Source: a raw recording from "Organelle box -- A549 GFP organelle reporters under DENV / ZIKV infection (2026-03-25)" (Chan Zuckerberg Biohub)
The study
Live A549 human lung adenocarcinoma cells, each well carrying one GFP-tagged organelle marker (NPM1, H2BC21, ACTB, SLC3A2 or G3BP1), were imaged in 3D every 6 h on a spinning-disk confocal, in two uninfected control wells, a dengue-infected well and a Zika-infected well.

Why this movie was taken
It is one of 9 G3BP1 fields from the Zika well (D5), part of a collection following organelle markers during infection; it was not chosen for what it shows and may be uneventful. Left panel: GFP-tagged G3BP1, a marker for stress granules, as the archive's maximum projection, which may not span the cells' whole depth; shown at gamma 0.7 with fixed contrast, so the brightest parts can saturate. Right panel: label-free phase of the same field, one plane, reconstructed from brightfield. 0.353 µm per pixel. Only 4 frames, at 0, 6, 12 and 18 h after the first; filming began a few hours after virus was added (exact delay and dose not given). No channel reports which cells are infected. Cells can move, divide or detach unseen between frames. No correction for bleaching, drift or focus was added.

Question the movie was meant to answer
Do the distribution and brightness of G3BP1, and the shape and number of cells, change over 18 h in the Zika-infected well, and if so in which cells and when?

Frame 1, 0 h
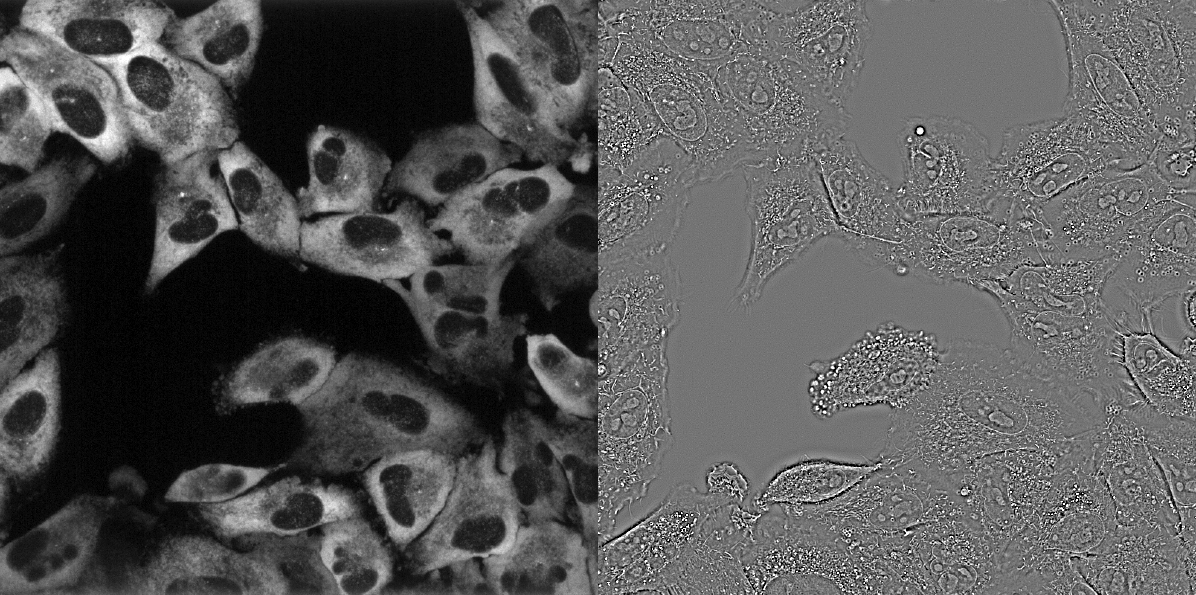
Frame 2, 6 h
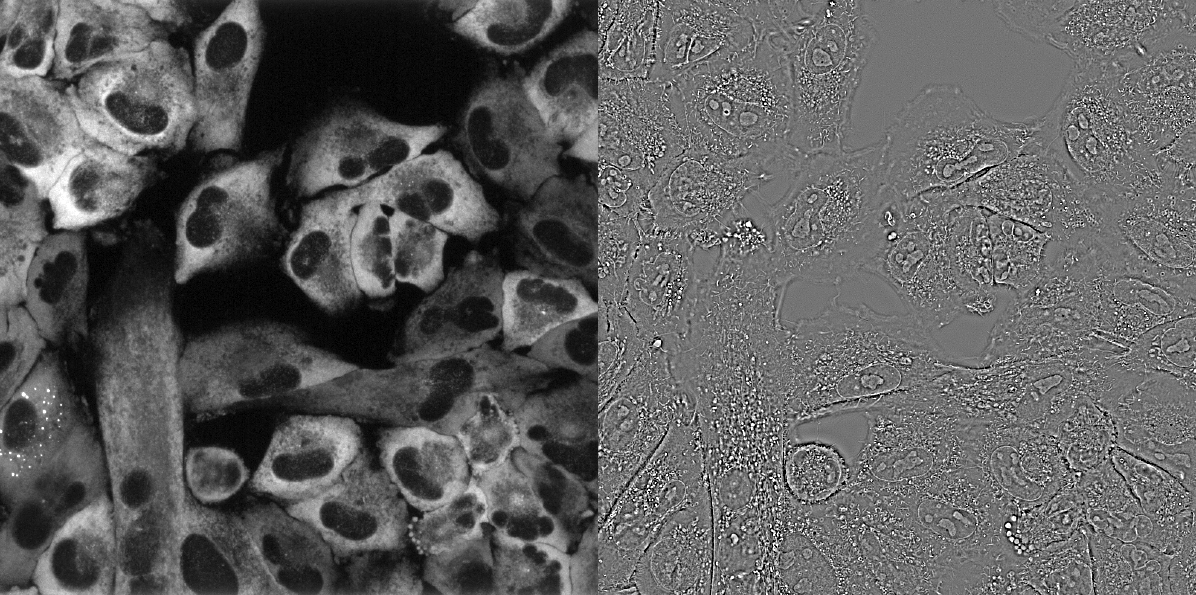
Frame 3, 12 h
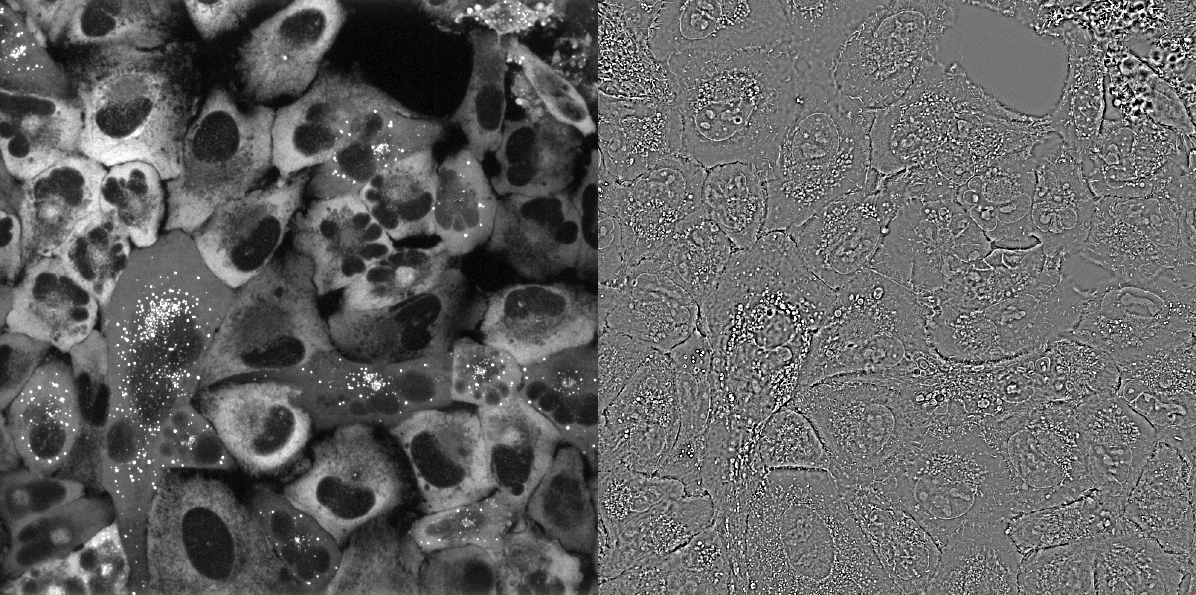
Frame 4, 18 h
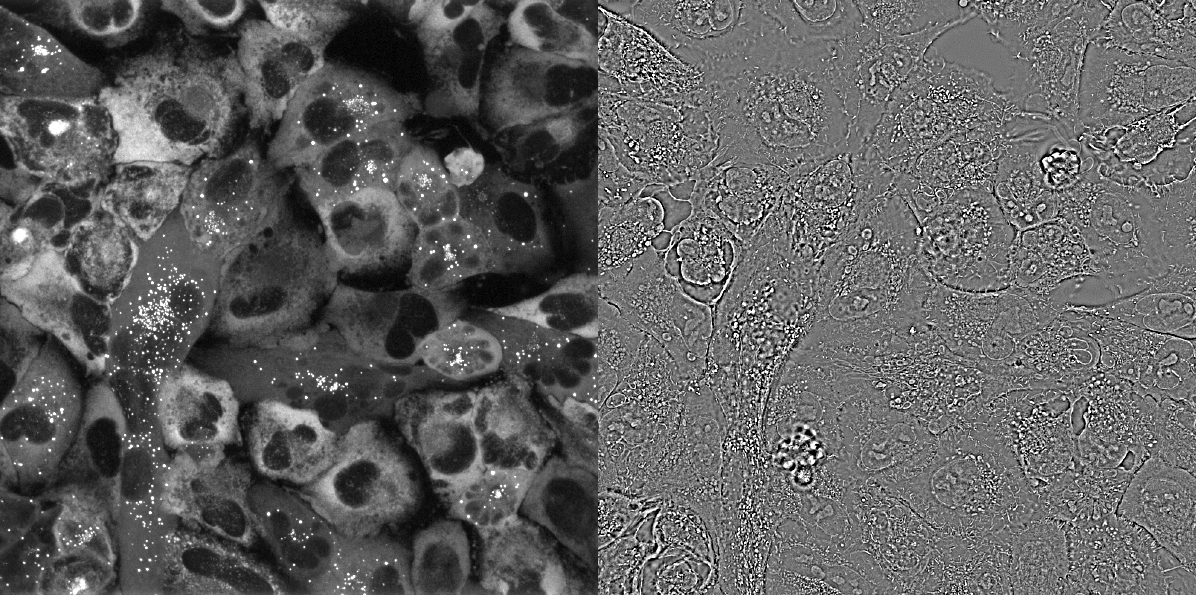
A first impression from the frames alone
Neighbouring cells appear to take two largely separate courses: many small foci in dim cytoplasm, or no foci with bright cytoplasm, a central patch and later mottling. Seen: the strap-like cell with about 200 foci borders cells with lobed nuclei, bright diffuse G3BP1 and a soft central patch but almost no foci. At 18 h the second group becomes mottled, rounds or retracts, while the strap-like cell stays spread. Known: Zika can suppress stress granules, and PKR or RNase L activation produces G3BP1 foci. Inference: the two states could be cells that sensed viral RNA and shut down translation, and cells where virus blocked the sensing and damage followed. The separation is incomplete, because other focus-bearing cells also have lobed nuclei.

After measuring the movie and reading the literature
Two G3BP1 patterns among Zika-well cells, incompletely separated
In the Zika well some cells gather G3BP1 into dozens to hundreds of tiny dots while touching neighbours keep it spread out or in one soft patch, but the two kinds overlap in brightness, nuclear shape and later damage, so this does not show two clean fates.

The tests that would decide the idea, viral antigen, nascent protein and PKR or RNase L knockouts, cannot be run on this archive, and cell-by-cell tracking was not done. The measurable part of the claim, that the two states separate, mostly came out against it.

What is seen: in the Zika well G3BP1 gathers into small round foci in some cells. Detected foci rose in 3 of 3 Zika fields (main: 56 to 782 over 18 h). Two uninfected fields stayed at 8-37, except one crowded last frame at 101; the dengue field reached 149. The strap-like cell holds about 221 of 616 foci at 12 h and touches lobed-nucleus cells that have almost none. All 6 sampled lobed patch cells were brighter than it, one barely. At 18 h about 4 of 5 cells at that position are mottled, rounded or carry a blob, while the strap cell stays spread.

What does not hold: focus cells tend to be dimmer when pooled (AUC 0.73), but only 1 of 3 Zika fields is significant alone, and automatic tiles agree in only 4 of 9 field-frames. The strap cell was about equally dim before foci, so its dimness more likely reflects spreading or reporter level (inference). One dengue focus cell is brighter than its neighbours. About 7 of 11 focus cells at 12 h have lobed or multipart nuclei, and at least four focus-bearing cells are mottled or rounded at 18 h. A site of mainly focus-free lobed cells at 12 h holds focus-bearing ones at 18 h. Smoothing of the strap cytoplasm at 12 h had faded by 18 h and was not significant across cells (p=0.51).

Imaging: maximum projection makes spread cells look dim and can stack foci, and fixed contrast saturates foci and blobs. It can therefore produce part of the brightness split and bias counts, but not the foci themselves, since controls were processed alike. Six-hour gaps leave identities uncertain.

Known: RNase L is reported active in a substantial fraction of A549 cells during Zika infection, RNase L bodies are small and round, its effects vary between cells, and G3BP1 colocalises with Zika dsRNA and envelope in Huh7. Variable or staggered RNA sensing is the best account; RNase L bodies are inferred, and viral blocking in the patch cells is untested. What remains new is a live view of touching cells in different states, and a weak lead, from one strap cell, that granules and survival are linked.

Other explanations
1) Same path at different stages (about 0.5, overlaps with the best explanation). For: a site with mainly focus-free lobed cells at 12 h holds focus-bearing lobed cells at 18 h, and some mottled cells have foci. Against: about 4 of 5 of the strap's neighbours changed without many foci; identities over 6 h are unproven.
2) Two true fates, sensing versus viral block (about 0.1). For: the strap contrast. Against: overlap in brightness, lobing and damage.
3) Canonical PKR-dependent stress granules (about 0.25). G3BP1 alone cannot exclude it.
4) Infected versus uninfected neighbours (about 0.2 for the whole contrast). Untestable here; patches and mottling look commoner in virus wells, by eye.
5) Brightness split from expression level and cell thickness (about 0.7 for the dimness part). For: the strap cell was as dim before foci and is very spread.
6) Imaging artefact for the foci (under 0.05). Against: absent or sparse in controls at the same fixed contrast.

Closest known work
Nearest: PMC13336449 (opened): RNase L active in a substantial fraction of wild-type A549 during Zika infection, sfRNA in P-bodies and RLBs. Differs: fixed cells, UCHL3 focus. Left as new: only live views of touching cells in different states.
PMC11234502 (opened): review; RLBs in flavivirus infection, A549 tends to activate RNase L before PKR.
PMC7008361 (opened): RLBs smaller and rounder than stress granules, p-eIF2α independent; passages read concern dsRNA.
PMC8177694 (opened): RNase L effects vary between cells; mRNA export readout, dengue and influenza.
PMC6613768 (opened): Zika-infected Huh7, about 10% with TIA-1 foci (1-25% across markers); G3BP1 colocalises with dsRNA and E. Fixed, other cell line.
PMC13288479 (opened): asymmetric juxtanuclear replication clusters in Zika-infected A549; p-eIF2α in 30-40% of cells; G3BP1 granules shown for West Nile.
PMC5225315 (opened): SG-like foci in Zika-infected Huh7; translation shut-off uncoupled from stress granules in flavivirus infection.
PMC10653888 (abstract only): PKR-dependent p-eIF2α in dengue and Zika.

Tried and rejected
Brightness as a separator: tendency only (AUC 0.73; 1 of 3 fields significant; tiles 4 of 9). Smoothing as a mark of focus cells: not significant pooled, and lost in the strap cell by 18 h. Dimming at focus formation: not seen. First hand patches hit edges or background; they were overlaid, moved, and errors dropped. A check printed nothing and was rerun more simply. Not run: automated segmentation, lobing score, lineage tracking, blind fate scoring; not possible here: viral antigen, dsRNA, p-eIF2α, PABPC1, nascent protein, PKR or RNase L knockouts.

